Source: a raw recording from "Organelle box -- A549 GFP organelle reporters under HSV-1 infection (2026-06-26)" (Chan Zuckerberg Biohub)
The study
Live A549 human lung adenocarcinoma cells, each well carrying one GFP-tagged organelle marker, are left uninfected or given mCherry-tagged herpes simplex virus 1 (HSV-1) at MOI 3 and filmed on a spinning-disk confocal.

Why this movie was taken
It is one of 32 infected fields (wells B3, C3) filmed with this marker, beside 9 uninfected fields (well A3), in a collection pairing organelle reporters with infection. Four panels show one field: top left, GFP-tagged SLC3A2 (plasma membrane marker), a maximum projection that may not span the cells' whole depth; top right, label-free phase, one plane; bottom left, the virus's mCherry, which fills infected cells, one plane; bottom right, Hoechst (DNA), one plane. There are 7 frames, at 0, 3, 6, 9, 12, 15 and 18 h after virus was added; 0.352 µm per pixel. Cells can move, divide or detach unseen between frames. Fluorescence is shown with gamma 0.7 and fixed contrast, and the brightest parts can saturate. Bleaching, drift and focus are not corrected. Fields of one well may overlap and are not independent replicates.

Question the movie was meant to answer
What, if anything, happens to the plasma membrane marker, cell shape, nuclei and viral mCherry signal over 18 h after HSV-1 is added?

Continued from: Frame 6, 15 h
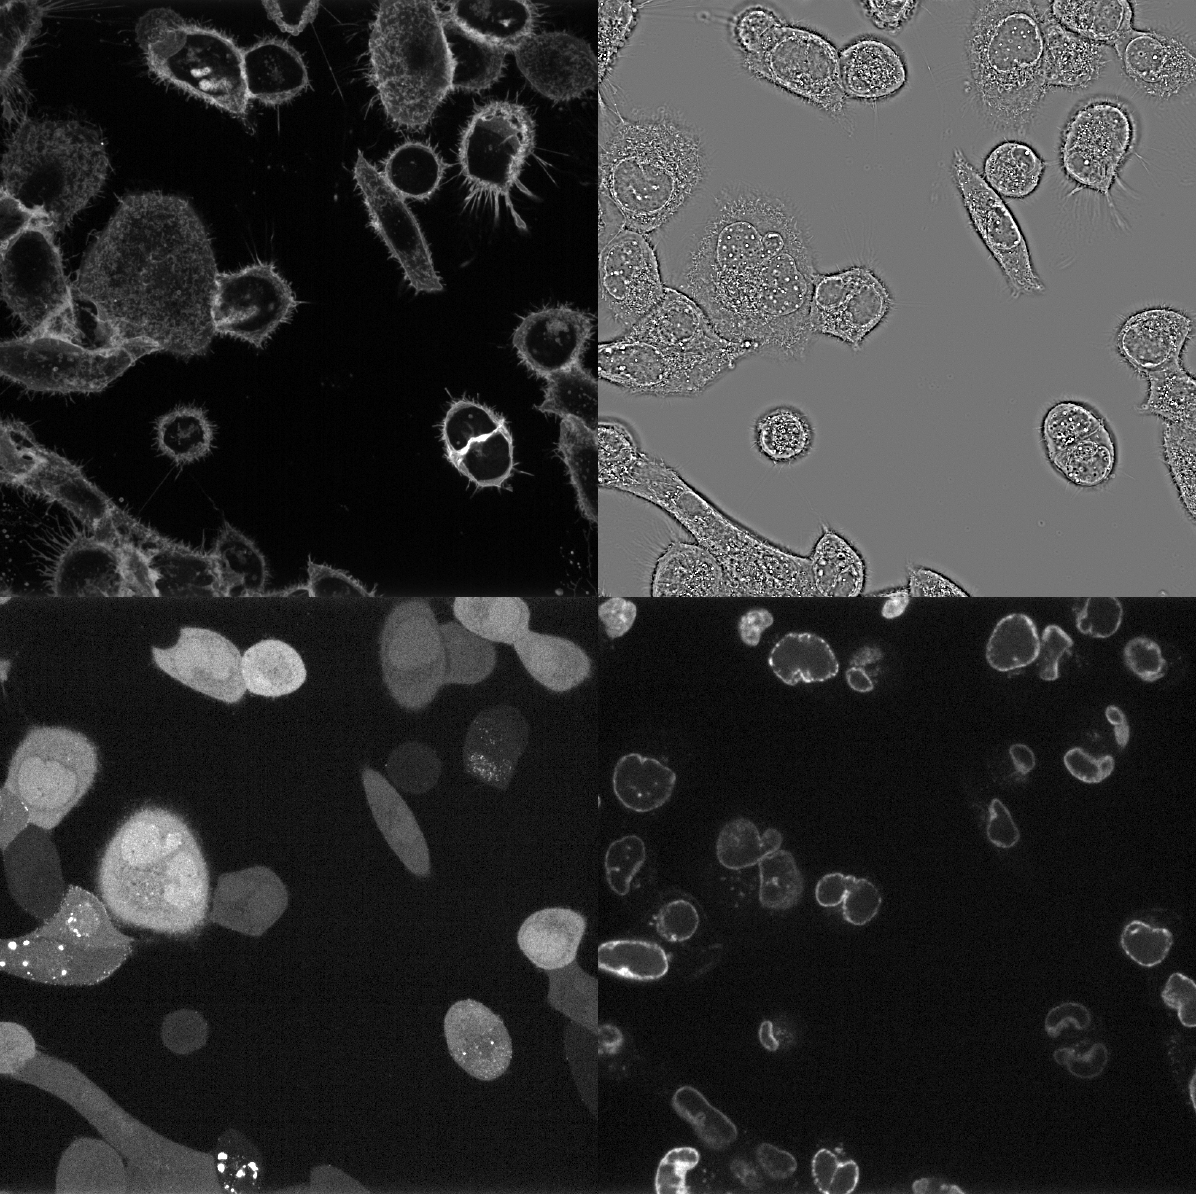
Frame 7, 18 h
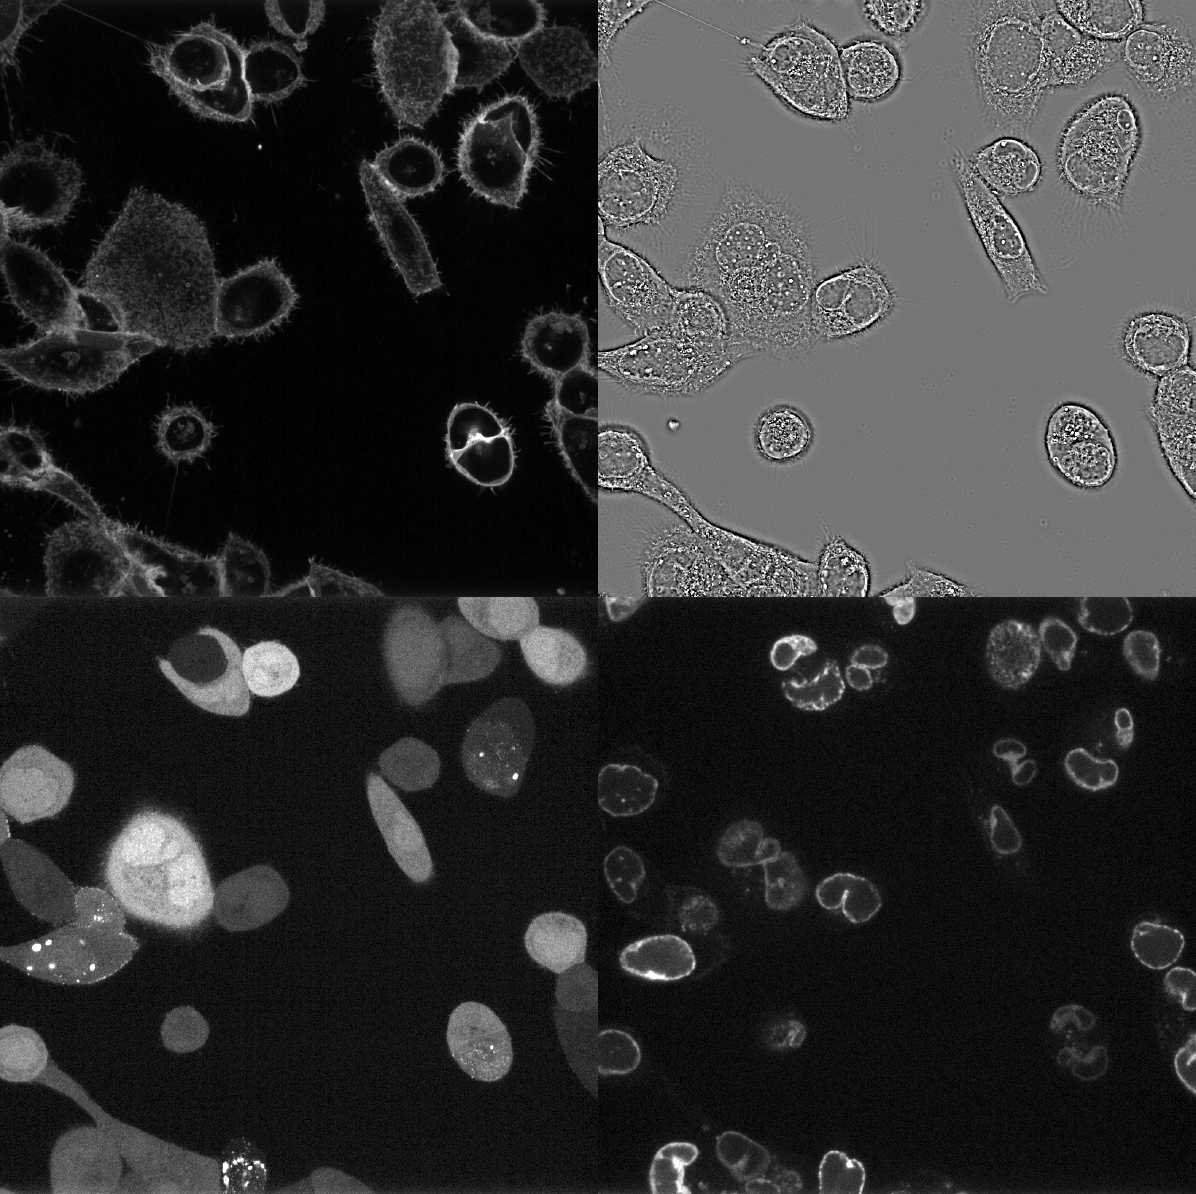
The teardrop cell now partly encloses a neighbour. The small round cell that notched its upper-left end at 15 h sits within its outline, ringed by SLC3A2, while the teardrop cell's mCherry forms a crescent and its DNA rim is indented. The inner region carries only about an eighth of the teardrop cell's mCherry, so their cytoplasms have probably not mixed. Entosis-like invasion or engulfment could explain this, as could one cell pressing deeply over another.

Late-expressing cells keep catching up: mCherry rises in the rounded upper-right cell touching the slender one and in the isolated round cell. In the two cells under one outline, fine puncta give way to fewer, larger ones, possibly coalescing aggregates, and the SLC3A2-lined fold still sets apart the smaller nucleus in a slightly dimmer compartment, which favours overlap or enclosure over full fusion.

The formerly knobbly cell shrinks and rounds, and its mCherry falls to near that of its elongated neighbour, although an SLC3A2 seam still separates them. The broad infected cell at the left contracts, but the lobed-nuclei cell stays spread. SLC3A2 remains at surfaces and contacts without a clear nuclear rim, its projected total now about a third of the starting value, and the compact pair's partition condenses into a thick central fold.

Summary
HSV-1 brings its DNA to the nucleus, and expression of its genome fills these A549 cells with mCherry, while GFP-SLC3A2 reports their surface membrane. At 0 h most cells are spread and none shows mCherry. By 3 h several withdraw their lamellae, and by 6 h many stand on SLC3A2-rich spikes, probably retraction fibres; cell cover falls from about 70% to 55% of the field. Faint mCherry first appears at 6 h, covers about half the nuclei at 9 h and most by 12 h, at very unequal levels. Hoechst-stained DNA moves to rims and crescents in about two fifths of nuclei at 6 h and in most from 9 h, probably as replication compartments displace host chromatin. Shape changes run both ways: the lobed-nuclei cell narrows at 6 h, broadens again by 9 h and stays spread, whereas other cells stay round. SLC3A2 stays mainly at surfaces and contacts, with local folds and internal patches, but its projected signal falls to about a third. Two upper-right cells share one outline from 12 h, and at 18 h the teardrop cell appears to hold a neighbour.

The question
The movie and its companions answer much of it. Viral mCherry is absent at 0 and 3 h, faint at 6 h and widespread by 12–18 h; three uninfected fields show none. DNA rims appear from 6 h here and almost never in those fields, although blurred nuclei at 0 h weaken the baseline. Cells retract from 3 h here, and two other infected fields, one in another well, lose cover too, while uninfected cells spread and divide to fill almost the whole field. Contraction is therefore associated with infection, although some cells re-spread and shape does not track mCherry level cell by cell. The controls come from one well, and factors in the inoculum are not excluded. SLC3A2 shows no wholesale relocation or distinct nuclear rim; a maximum projection could hide a weak one. Its total falls to about 34% here and to 27–39% in the other infected fields, but rises to 113–180% in uninfected ones, where cells also multiply. Bleaching alone is thus unlikely to explain the loss. Projections that miss the tops of rounded cells contribute, but the signal also falls in a spread cell. Late loss of many host proteins is known in HSV-1 infection (PMC7539533); whether SLC3A2 is degraded, made less or hidden is not shown.

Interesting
1. The teardrop cell surrounds a weakly mCherry-positive region at 18 h, after being notched by a small round cell at 15 h. Two upper-right cells similarly share an outline from 12 h, with separate nuclei and an SLC3A2-lined fold inside. This could be entosis, engulfment or deep overlap; fusion is not excluded for the upper-right pair. Close enclosure is likely; complete internalisation is uncertain. Z-stacks at short intervals, with ROCK inhibition, would test it.

2. mCherry takes different forms: the lobed-nuclei cell concentrates it over its nuclei at 12–18 h while its DNA stays comparatively diffuse, whereas the formerly knobbly cell carries puncta from 6 h. These may reflect different infection stages or aggregation of the reporter. The contrast is clear, its meaning is not. Staining for ICP8, capsids and glycoproteins would help.

3. The compact pair keeps its shared partition for 18 h, and this SLC3A2-rich membrane buckles by 15 h and condenses into a central fold by 18 h while the marker dims across the field. Stalled separation of daughters or virus-altered contact trafficking could explain it. The remodelling is clear, but viral causation is a guess. Comparing uninfected pairs and imaging cadherin, midbody markers and viral glycoproteins would test this.

